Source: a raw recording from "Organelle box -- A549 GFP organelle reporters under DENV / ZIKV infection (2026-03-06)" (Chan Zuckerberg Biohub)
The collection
Live A549 human lung adenocarcinoma cells, each well carrying one GFP-tagged organelle marker, were imaged in 3D every 6 h on a spinning-disk confocal in two uninfected wells, a dengue-infected well and a Zika-infected well. With this marker there are 18 uninfected, 9 dengue and 9 Zika fields; fields of one well may overlap and are not independent replicates.

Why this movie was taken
It is one uninfected control field, well A5, for comparison with the infected wells; it was not chosen for what it shows. Left panel: GFP-tagged ATP1B3, a plasma membrane marker, as a maximum projection that may not span the whole cell depth, shown with gamma 0.7 and fixed contrast; the brightest parts can saturate. Right panel: label-free phase of the same field, one plane, reconstructed from brightfield. There is no nuclear or infection channel. Scale 0.353 µm per pixel. Only 4 frames, at 0, 6, 12 and 18 h after the first frame; in infected wells filming began a few hours after virus was added. Cells can move, divide or detach unseen between frames. Bleaching, drift and focus are not corrected.

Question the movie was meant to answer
Without virus, what do the distribution and brightness of the ATP1B3 signal, and the shape, number and arrangement of the cells, look like over 18 h, and do they change?

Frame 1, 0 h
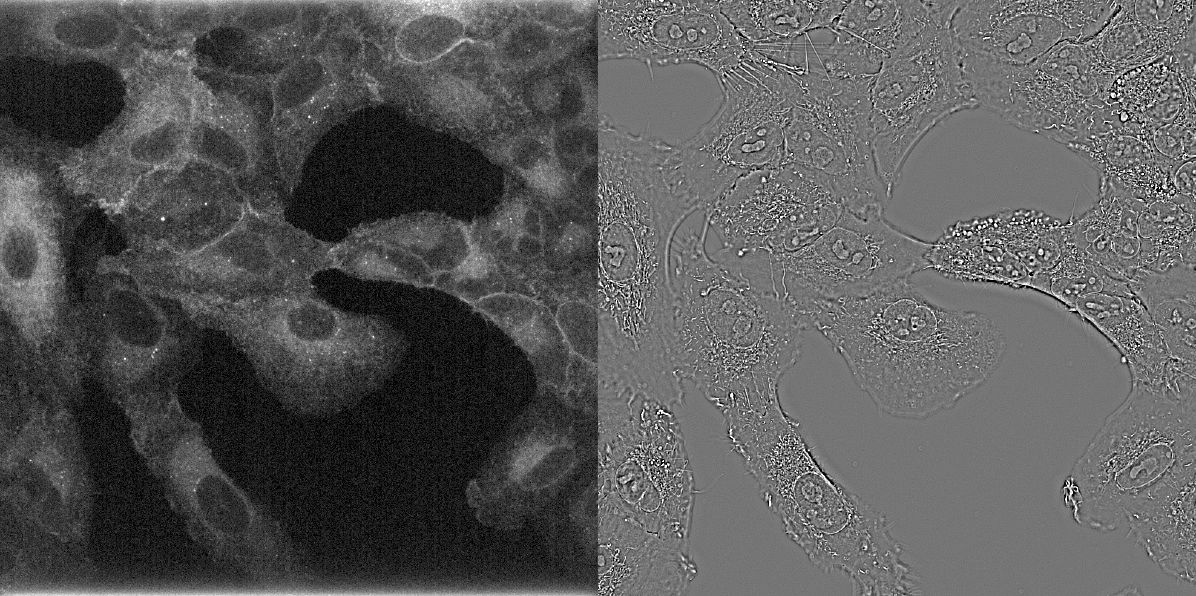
These are A549 cells, a lung adenocarcinoma line that grows as an epithelial-like sheet, carrying GFP on ATP1B3, the β3 subunit of the Na,K-ATPase. From other work, the β subunit assembles with the catalytic α subunit in the ER and helps it fold and reach the plasma membrane, where the pump exports three Na⁺ and imports two K⁺ per ATP, sustaining ion gradients and cell volume. As an uninfected control, this field shows how marker and cells change through growth and migration alone.

The cells are well spread and form an incomplete monolayer around bare gaps. ATP1B3 traces thin lines at many cell–cell contacts, where two neighbouring membranes probably stand edge-on to the view. It also spreads across cell bodies, often stronger around the darker nuclei; that could be upper and lower membrane summed by the projection, thicker cytoplasm, or pump still in the ER and Golgi. Scattered puncta are probably endosomes or other transport vesicles. Brightness differs between neighbours, suggesting uneven expression, though cell thickness contributes.

In phase, nuclei are intact with clear nucleoli, and one cell extends a broad, thin lamella into the central gap, a shape typical of migration. I see no clearly rounded mitotic cell or widespread blebbing, so the culture looks healthy, with room to spread.

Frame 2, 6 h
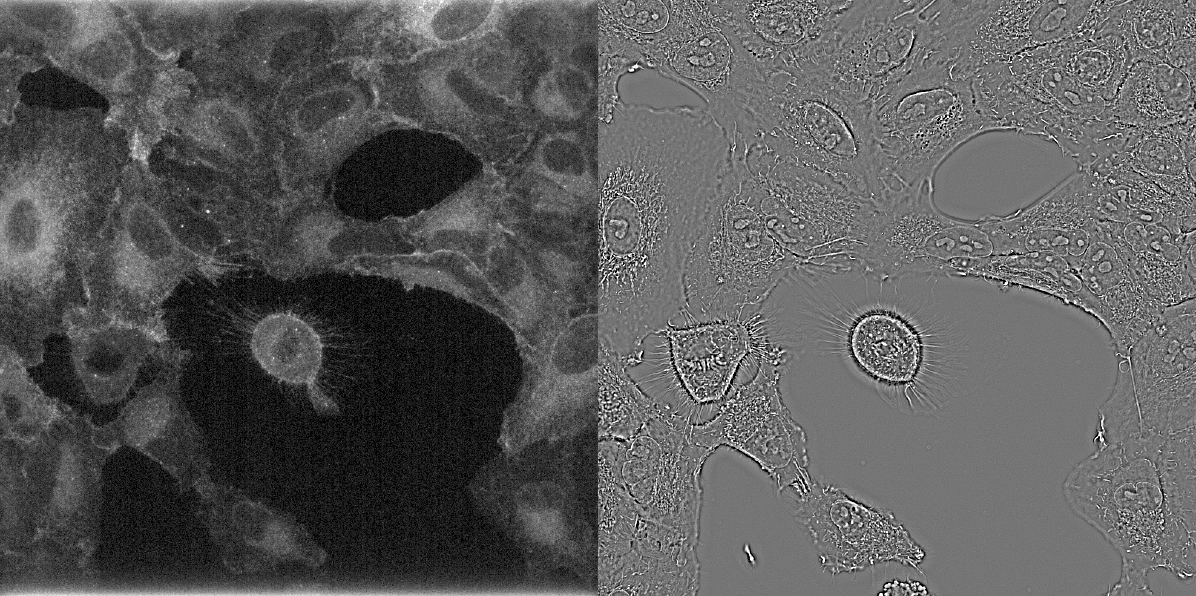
Two cells have entered mitosis while the sheet remodels around them. In the central gap, a cell has rounded up, very probably the one that had the broad lamella. ATP1B3 outlines its rim and many fine radiating threads, probably retraction fibres: membrane tethers left at old adhesion sites as the cell body contracts. Its nuclear outline and nucleoli are gone, and short rod-like bodies, probably condensed chromosomes, gather in a central ATP1B3-poor zone. This fits prometaphase, or metaphase seen obliquely. Fibres alone would not prove mitosis, since detaching interphase cells also leave them (PMC10165398). To its left, a second cell has contracted amid fibres, and phase shows a row of chromosome-like bars across it, also in an ATP1B3-poor zone: probably a metaphase plate. At the lower field edge, a separate small, heavily blebbed cell may be dying.

Neighbours spread meanwhile. The upper central gap has roughly halved and the upper-left gap has shrunk further, as the bright cell at the left margin spreads a broad, thin lamella to its edge. The large gap has widened slightly, because the rounding cell gave up ground.

Several sharp contact lines have faded or moved, through rearrangement or focus, without an obvious overall change in ATP1B3 brightness. The rounded cell's bright rim need not mean more pump, since steep membrane and a taller cell add signal in projection.

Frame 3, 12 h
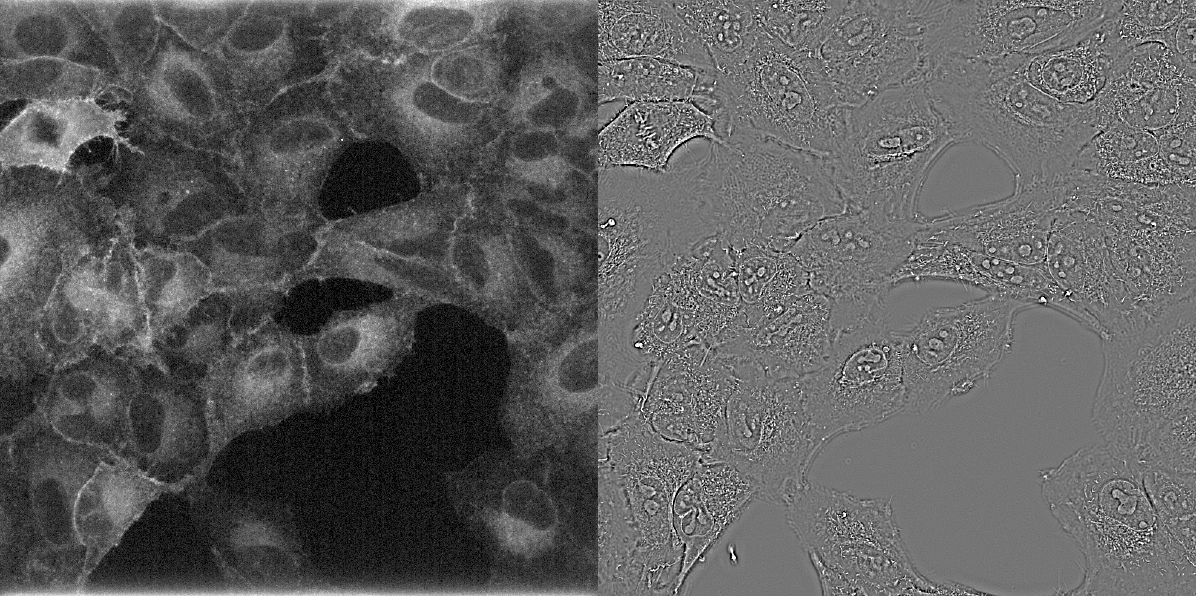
The sheet keeps closing its gaps, and the 6 h mitoses have probably finished while another cell now divides. Where the isolated round cell stood, two spread cells of similar brightness lie side by side, each with an intact nucleus, joined by a thin ATP1B3-lined contact. They are probably its daughters, but division fell between frames and neighbours could have migrated in. From other work, daughters respread along retraction fibres into the mother's old footprint (PMC7614879); here the pair bridges to the sheet, cutting a small gap off the large one. The second mitotic cell, on the left, is also gone. Its surroundings hold spread cells with interphase nuclei, so it has probably divided too, though I cannot assign its daughters.

Beside the remnant of the upper-left gap, a compact, very bright cell with ragged, fibre-edged margins is probably in metaphase: it lacks a nuclear outline, and a row of chromosome-like bars crosses an ATP1B3-poor zone. It remains angular, with broad links to its neighbours, so rounding is incomplete. Thickness, higher expression or both could explain its brightness.

The upper central gap has narrowed further. Sharp ATP1B3 contact lines are again prominent, consistent with renewed junctions, though focus may contribute. Most other cells show no obvious change in brightness.

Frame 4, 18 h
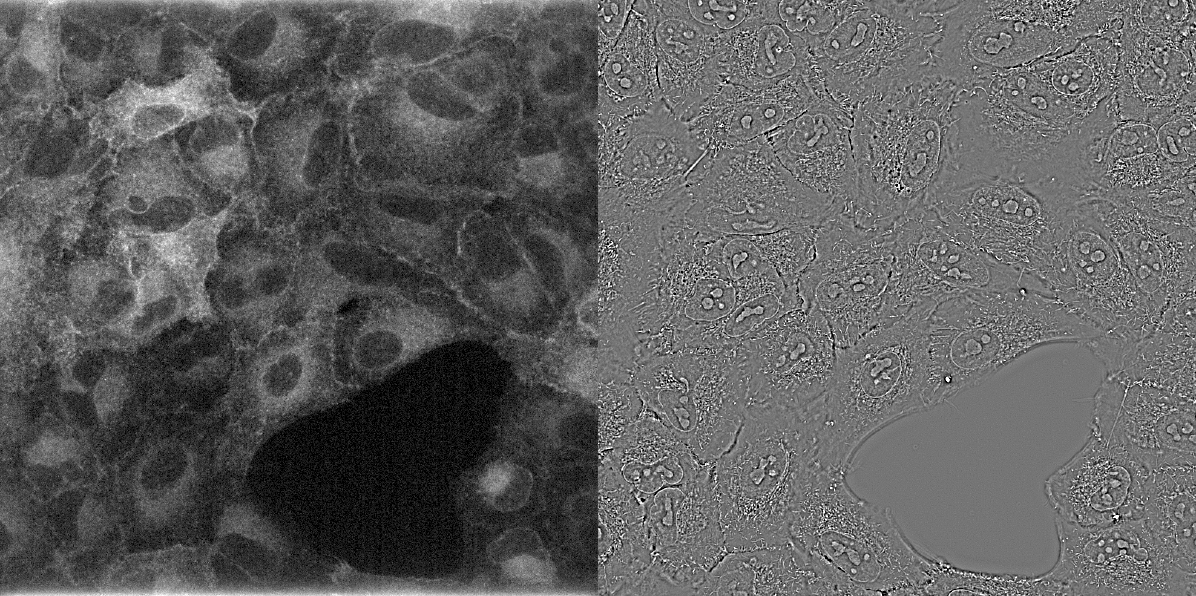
The sheet is now nearly continuous, with only about a tenth of the field still bare. Cells have covered the upper central, upper-left and lower-left gaps, and only a sliver remains of the small gap cut off by the presumed daughter pair. The large gap has shrunk a little more. Its smooth, inward-curving margins suggest edges under tension, perhaps from actin cables, as reported at concave gap edges in other epithelia (PMC12527913), though actin is unlabelled. Spreading, migration and added cells could all contribute to closure.

The presumed daughters still border this gap with intact nuclei, now farther apart. An ATP1B3 line and a serrated edge in phase still lie between them, beside a dim strip that may be a thin cell margin, so they probably remain joined through a rearranged contact.

The bright metaphase cell is gone. Two very bright, spread territories with interphase nuclei now lie nearby, about 50 µm apart. Either could include a daughter, but lineage is uncertain. Both are about as bright as that cell or brighter, so strong ATP1B3 signal does not require mitotic contraction.

ATP1B3 still marks contacts, less crisply on the left, and several cells show a patch beside the nucleus, possibly ER–Golgi pump or thicker cytoplasm. The left half has brightened while the right half is nearly unchanged.

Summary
A549 cells form an epithelial-like sheet. ATP1B3, the Na,K-ATPase β3 subunit, marks their contacts, cell bodies and scattered puncta. From other work, β subunits help the pump fold and reach the plasma membrane, where it sustains ion gradients (PMC8192048).

At 0 h, spread cells surrounded several bare gaps, and one extended a broad lamella into the central gap. By 6 h, neighbours had advanced into the upper gaps, while two cells were probably in mitosis: one, very probably the lamella-bearing cell, rounded amid ATP1B3-marked retraction fibres, the other carrying a probable metaphase plate. By 12 h, a spread pair, probably daughters, stood where the round cell had been, and a very bright cell at upper left was probably in metaphase. By 18 h it too was gone, most gaps were covered, and the large one was smaller and smooth-edged. Spreading, migration and division probably all contributed, though no separation of daughters was caught.

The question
This movie answers it partly. All four frames show ATP1B3 at contacts and across cell bodies, with uneven brightness between cells. The median signal over cells rose modestly, by about 9% before and 24% after background subtraction, mostly in the left half. Three other uninfected fields also rose, by 15–47% after subtraction. Crowding, focus and bleaching are not separated, so this is not proof of more pump per cell.

Bare area fell from about 27% to 10%. By eye, nuclei numbered about 30, 30, 37 and 42, with edge cells uncertain and crossing possible. Most cells stayed flat with intact nuclei; the exceptions were the mitotic cells and one blebbed cell at the 6 h field edge. One field cannot establish the uninfected norm.

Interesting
1. The rounded cell at 6 h keeps ATP1B3 on its retraction fibres, and a spread pair occupies its place at 12 h. The fibres could guide daughter respreading. Division is likely; guidance is speculative here. Imaging every few minutes with DNA and adhesion markers would test both.

2. Juxtanuclear ATP1B3 patches, visible in some cells in every frame, could be pump held in the ER–Golgi, recycling endosomes or thicker cytoplasm. The patches are clear; their identity is not. Golgi, ER and endosome co-labels in z-stacks, plus surface-only labelling of ATP1B3, would distinguish these.

3. At upper right, two closely apposed nuclei appear from 6 h onward. At 12 h a sharp ATP1B3 line and phase edge separate them, which favours one cell lying over another; at 18 h the line is fainter. A binucleate cell is less likely. Full-depth membrane and DNA imaging would settle it.

